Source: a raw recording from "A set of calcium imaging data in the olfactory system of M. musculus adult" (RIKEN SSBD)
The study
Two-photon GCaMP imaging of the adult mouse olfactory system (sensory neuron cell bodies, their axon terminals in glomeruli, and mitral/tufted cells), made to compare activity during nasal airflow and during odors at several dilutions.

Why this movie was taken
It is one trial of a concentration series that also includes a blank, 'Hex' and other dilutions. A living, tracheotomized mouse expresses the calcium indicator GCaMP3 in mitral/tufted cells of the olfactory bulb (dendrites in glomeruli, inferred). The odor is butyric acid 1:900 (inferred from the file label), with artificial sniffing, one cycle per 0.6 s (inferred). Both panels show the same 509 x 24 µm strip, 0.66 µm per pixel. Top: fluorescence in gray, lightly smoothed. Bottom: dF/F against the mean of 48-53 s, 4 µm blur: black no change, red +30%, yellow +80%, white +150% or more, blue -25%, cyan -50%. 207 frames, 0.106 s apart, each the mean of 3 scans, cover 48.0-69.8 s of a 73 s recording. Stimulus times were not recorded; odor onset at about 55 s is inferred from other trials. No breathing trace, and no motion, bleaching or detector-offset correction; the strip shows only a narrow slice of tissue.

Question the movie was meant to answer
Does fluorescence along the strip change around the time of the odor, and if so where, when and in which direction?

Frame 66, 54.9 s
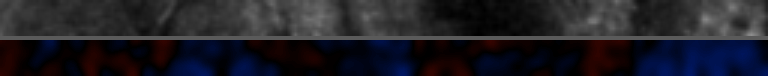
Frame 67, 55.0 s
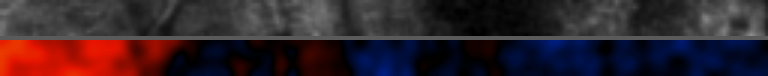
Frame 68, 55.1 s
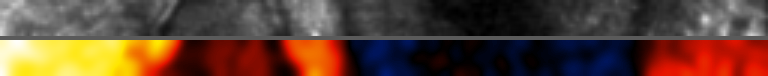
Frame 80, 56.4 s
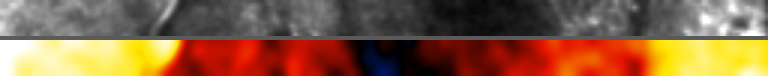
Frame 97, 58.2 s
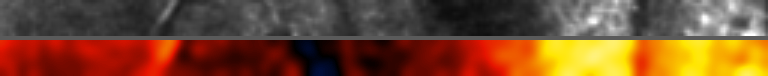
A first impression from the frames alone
The far right sniff pulse moves progressively earlier and ends in antiphase. Seen in sampled frames: at 66.8 and 68.1 s the far right is up while the left-hand outputs are down, and at 67.3, 67.8 and 68.4 s the reverse. Earlier measurements give a lead over the patch beyond the gap of about 0.08 s before odor, 0.18 s during it and 0.24-0.3 s afterwards, with no change in the blank. It keeps moving as the response fades, so it does not simply track response strength. Established in other work: odors shift mitral/tufted activity within the sniff. Inference: a lasting phase change may come from recruited feedback inhibition cutting off the later part of each pulse, or from lingering odor advancing the drive.

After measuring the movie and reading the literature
Sniff pulse keeps shifting earlier after odor ends
In one small region of one mouse's olfactory bulb, in both butyric acid trials, the activity pulse tied to each artificial sniff came about 0.1 s earlier during the odor and then slid a further 0.08-0.12 s earlier after the odor apparently ended, while the response itself was fading.

The cause cannot be tested here: there is no airflow or odor record, no receptor input and no raw scans, and odor offset is inferred from when the patch switches off. What can be tested is whether the shift is real.

The far right of the strip pulses once per artificial sniff. During butyric acid 1:900 its pulse moves 0.106 s earlier, and by the end 0.222 s earlier. The patch beyond the gap stays within 0.01 s and the area left of the gap within 0.03 s, so the far right moves and not its reference. It steps, holds a plateau, then glides earlier again from about 61.8 s. Butyric acid 1:300 does the same (2 of 2 trials). The blank stays within 0.005 s although its pulse grew by over a third, and neither 'Hex' trial shows the glide. True antiphase with most outputs is reached only in the 1:900 trial.

Some measurements narrow the claim. The left field, the oblique stripe and the third column also run 0.06-0.13 s early at the end of both butyric trials. Early timing after odor is thus not unique to the far right; what is unique, in 1 of 6 outputs, is moving further away from normal while these others come back. The left field in 'Hex' also advances during odor (0.07-0.14 s) and then returns, so the glide is not a general sequel to a phase advance.

The step is probably ordinary: mitral cells are known to advance when odors excite them (PMC7378796). It also includes narrowing, since the end of the pulse moves more than its onset. The first reader's cut-off idea therefore has some support there. It does not explain the glide, where onset keeps moving and width mostly recovers. Lingering odor changing the drive remains open. So does a changing mix of one early and one late pulse, which free-weight fits cannot exclude. If that is right, no pulse moves and only the balance changes.

The glide is the unexplained part. Dilution and adaptation delay responses by a few to about 24 ms (PMC4672005), yet here timing advances as the response fades.

Processing is an unlikely source. Averaging three scans, averaging rows and the 0.106 s frame act equally on the blank and on neighbors of the same strip. They do blur the pulse nearly to a sine, so onset and width are model-based. The excerpt ends at 69.8 s, before any recovery.

The next test is to image receptor terminals of this glomerulus with odor measured in the nose, at two sniff periods, following the glide to recovery.

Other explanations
Changing mix of an early and a late pulse of fixed phase: about 30%, not excluded. With free weights an early component leading by 0.24 or 0.27 s reproduces all epochs with positive weights; both components must then grow 4-11 times in odor, and at 0.24 s in Bua900 the late one ends below baseline (0.009 against 0.023). At a 0.20 s lead a negative weight is needed in Bua900. Only the fixed-airflow version fails.
Feedback inhibition cutting the pulse short: a real possibility for part of the step (narrowing, second harmonic 0.10 to 0.20); about 10% as the cause of the glide, because onset keeps moving and width recovers. The steepest-fall estimate did move more (-0.27 to -0.28 s) than the rise (about -0.16 to -0.21 s), with ±0.04 error.
Lateral inhibition from rebounding left-hand outputs: about 15%; the far right had moved -0.166 s when L was nearly silent (amplitude 0.003).
Slow intrinsic or tonic excitability change: about 15%, untested.
Indicator decay: <3%; even 1.0 to 0.05 s gives under 0.1 s.
Motion, bleaching, pump drift or projection: <3%; same strip and clock, blank flat although its pulse grew from 0.054 to 0.074.

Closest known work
Nearest: PMC7378796 (opened). Putative mitral cells fire earlier in the sniff during excitatory odors (268.6 to 206.7 ms), more so with higher rate. Same: direction and rough size of the step. Left as new: further advance after odor while the response fades.
PMC4672005 (opened): dilution (2.9 ms) and adaptation (4.1 ms; 15-24 ms for sharp responses) delay excitatory responses, the opposite direction to the glide.
PMC8059884 (opened in part): glutamate drive to these dendrites varies in latency and can return slowly after odor; no progressive advance in passages read.
PMC5719977, PMC6597857, PMC6397952, PMC3610170, PMC3432043, all opened in part: slow history effects, inhalation timing by cell type, concentration steps, glomerular imaging, membrane rhythms; no equivalent in passages read.

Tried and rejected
Rejected: moving reference, wrong sniff period, light from neighbors, single hot spot, decay-only change, pure cut-off for the glide, simple dependence on strength, fixed airflow pulse plus one fixed odor pulse.
Tried and NOT rejected: two fixed-phase pulses with free weights.
Corrected from my first version: I called the shift region-specific and said neighbors keep or regain normal timing. In fact L, the oblique stripe and c3 are also early after butyric acid in 2 of 2 trials (end: -0.057 to -0.132 s). They move back toward normal as they rebound, whereas the far right moves away. I also called the whole movement rigid; the step is not.

